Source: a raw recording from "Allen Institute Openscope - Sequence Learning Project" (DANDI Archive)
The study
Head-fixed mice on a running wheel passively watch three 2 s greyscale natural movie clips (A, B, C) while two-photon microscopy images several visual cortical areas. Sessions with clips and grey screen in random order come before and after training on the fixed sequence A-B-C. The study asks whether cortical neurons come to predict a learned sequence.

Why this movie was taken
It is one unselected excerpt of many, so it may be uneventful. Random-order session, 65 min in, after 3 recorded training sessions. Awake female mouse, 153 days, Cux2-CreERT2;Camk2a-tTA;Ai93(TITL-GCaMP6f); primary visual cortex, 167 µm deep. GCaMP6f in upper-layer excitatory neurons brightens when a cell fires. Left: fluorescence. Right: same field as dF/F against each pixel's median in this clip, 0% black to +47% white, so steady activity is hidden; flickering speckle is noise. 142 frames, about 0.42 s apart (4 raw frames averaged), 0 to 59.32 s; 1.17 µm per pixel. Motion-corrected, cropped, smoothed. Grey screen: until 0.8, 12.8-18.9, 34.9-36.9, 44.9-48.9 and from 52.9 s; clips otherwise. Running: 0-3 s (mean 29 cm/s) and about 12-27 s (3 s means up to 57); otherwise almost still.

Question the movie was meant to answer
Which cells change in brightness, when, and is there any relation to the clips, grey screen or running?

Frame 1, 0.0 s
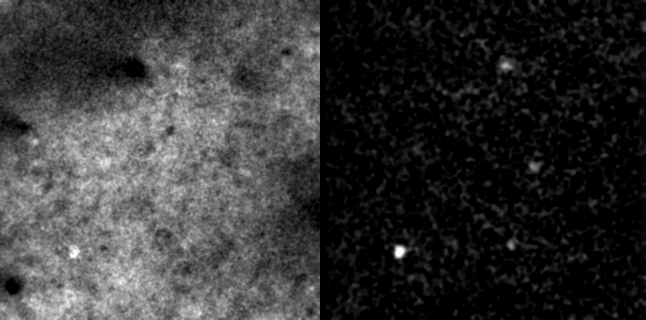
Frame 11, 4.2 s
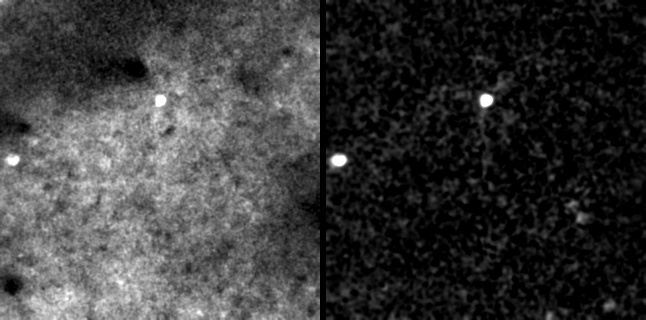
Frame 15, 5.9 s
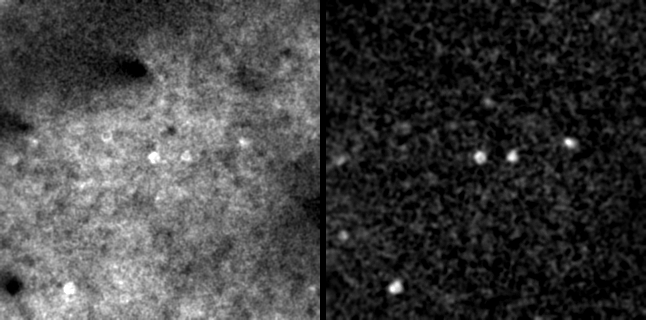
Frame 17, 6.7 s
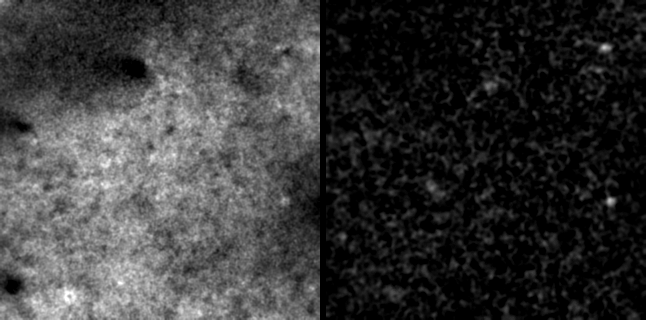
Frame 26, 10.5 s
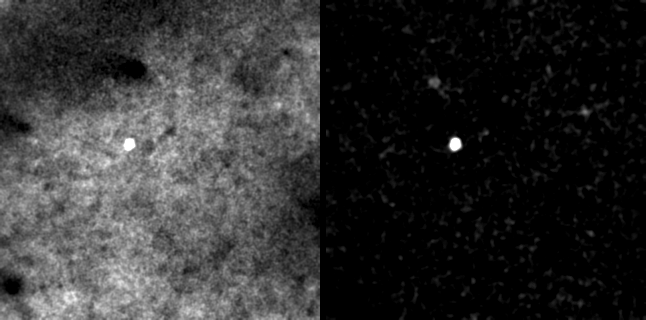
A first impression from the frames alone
Layer 2/3 cells report a stimulus sequence about 22 s later than the listed one. The same somata return in fixed orders at fixed times within 2 s presentations, and several do so while grey is listed (14.3, 18.1-18.9, 48.0-48.8, 54.3 s). The notes record that clip identity read from the training session fits the listed sequence in 7 of 20 clips, but in 14 of 14 when the list is moved 22 s later. Ongoing activity in true grey would hardly keep clip order and latency, so a clock error in this recording is the likeliest inference. If real, it changes any clip, grey or surprise analysis of this session.

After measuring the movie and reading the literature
Listed stimulus times run 22 seconds early
In this one-minute V1 recording the cells respond to the listed film clips in the right order but about 22 seconds after the listed times, almost certainly because stimulus times and images are misaligned, and not because the brain lags.

Not available: sync or photodiode records, the full session and the other planes. The cause of what follows is therefore untested.

Upper-layer V1 neurons fire at particular moments of a natural movie, so the active cells tell which clip is playing and how far it has run. The same field was imaged during training seven days earlier (registration r = 0.91), and templates from it place held-out training frames within 0.5 s in 87% of cases. At the listed times they identify 7 of 20 clips in the main movie; with the list moved 22.3 s later they rank 14 of 14 right, and grey slots match nothing. Singly, 10 of the 14 clearly exceed a strict phase-shifted null. Shuffling cells abolishes the peak.

A second test ignores the training movie and asks whether presentations with the same label evoke similar activity. It peaks at 22.4 s with nothing at zero (p = 0.0002). The lag is 22.25 s (22.2-22.3) and does not drift detectably.

By this method 3 of 3 sessions from other mice peak within 0.4 s of zero, also with only 37 s of data. The one other movie of the same session, in area PM 42 minutes earlier, prefers 22.8 s in 9 of 9 analysis settings, but is never significant over all lags. A constant session-wide offset is thus likely, not shown.

The plain explanation is that stimulus times and images are misaligned, and the cells respond normally to what was on screen. Replay of a random sequence across eleven intervening stimuli, with no response at the listed times, is not credible. Of four events that looked like responses to grey, two fall on clips in the shifted list, though only weakly matched; the other two precede its testable part, and one of them (17-19 s) matches clip B strongly.

Against this reading, mean activity does not fall in the shifted grey slots, as it does in grey for the other mice. Running did not reveal which clock is wrong. The lag is near eleven presentations (22.04 s), so a shifted table and a clock offset both remain possible.

Projection, smoothing and frame averaging (0.42 s) cannot create a 22 s lag. A wrong excerpt or time axis could; the same excerpting was right in three other sessions, which makes this less likely but does not exclude it.

The record as shown mentions no fault. The nearest paper opened, PMC12330691, names this dandiset but reports only an ROI-overlay problem. Stable movie-locked V1 responses are known (PMC8397750). What is left as new is a timing fault: no new biology, but important to anyone using the session.

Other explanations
1) Delayed cortical replay of the random sequence (<1%). For: the order is reproduced. Against: no response at lag 0; 11 intervening stimuli; no template match in shifted grey slots; 3 of 3 other mice at lag 0.
2) Clock drift growing with session time (4%). For: gives 22 s at 65 min; PM is not significant over all lags. Against: drift predicts about 8 s in PM, where the statistic is <=0.6, against 2.0-3.2 at 22-23.2 s; slope in the clip about 0.
3) Stimulus rows shifted by exactly 11 presentations (25%, subtype). For: 11 x 2.003 = 22.04 s. Against: measured 22.25 s (22.2-22.3), if the training clock is exact to 0.2 s.
4) Imaging frames mis-timed instead of stimuli (25%, subtype). Running should separate these, but no image measure followed running consistently: uninformative.
5) Error in excerpting this clip (about 20%, subtype). For: only processed clips were seen. Against: the stated frame numbers give 65 and 23 min as captioned (inference from frame interval); 3 other sessions are right.
6) Chance best lag (<0.1%). Against: label permutation and ROI shuffle.
7) Learned A-B-C expectation (<1%). Against: the decoded order is BBBCCC...BAABAABC.

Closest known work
NEAREST, PMC12330691 (passages read): names dandiset 000617 in an AI-notebook study and reports ROIs that would not line up with background images. Same dataset, different (spatial) problem; no stimulus timing in the passages found. Left as new: the 22 s timing fault in this session.
PMC8397750 (passages read): V1 L2/3 cells respond in precise episodes to repeated natural movies, stable across weeks. Explains why templates from 7 days earlier decode here; not about timing faults.
PMC10192216 (passages read): another OpenScope dataset; all clocks on one board, alignment validated by stimulus-onset traces. Same idea of a check; no offset in the passages read.
PMC10849505 (passages read): sequence learning in V1 L2/3, temporally specific activity in grey and at omissions; sub-second timing, unlike a 22 s lag.
PMC10619982 (opening only; not opened): movie-fields in the mouse visuo-hippocampal network.

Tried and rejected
Running as arbiter of which clock is wrong: frame shift, strip displacement, sharpness and median brightness did not follow running consistently, even in the training movie. Scattered high correlations (for example V1 brightness at +15 to +18 s, 0.76 over about 14 bins) were not repeated by other measures.
Mean activity in clip versus grey: no drop in grey at the 22.4 s lag in the main movie (clip -0.016, grey 0.008) and almost none in PM, whereas all three other mice show one at 0.4 s. This does not support the shift; activity is sparse and the number of slots small.
Slots before 22 s: some rank clearly (A 1-3 and 9-11, B 17-19, C 19-21 s) but the listed events lie before the clip.
PM all-lag significance: never reached. I earlier called the 22-23.2 s window pre-specified; its bounds were set after a check had shown the PM profile, so its p values (0-0.06 over 9 settings with 150 permutations; 0.03 and 0.005) are optimistic. Only the 22.4 s lag itself came from V1.

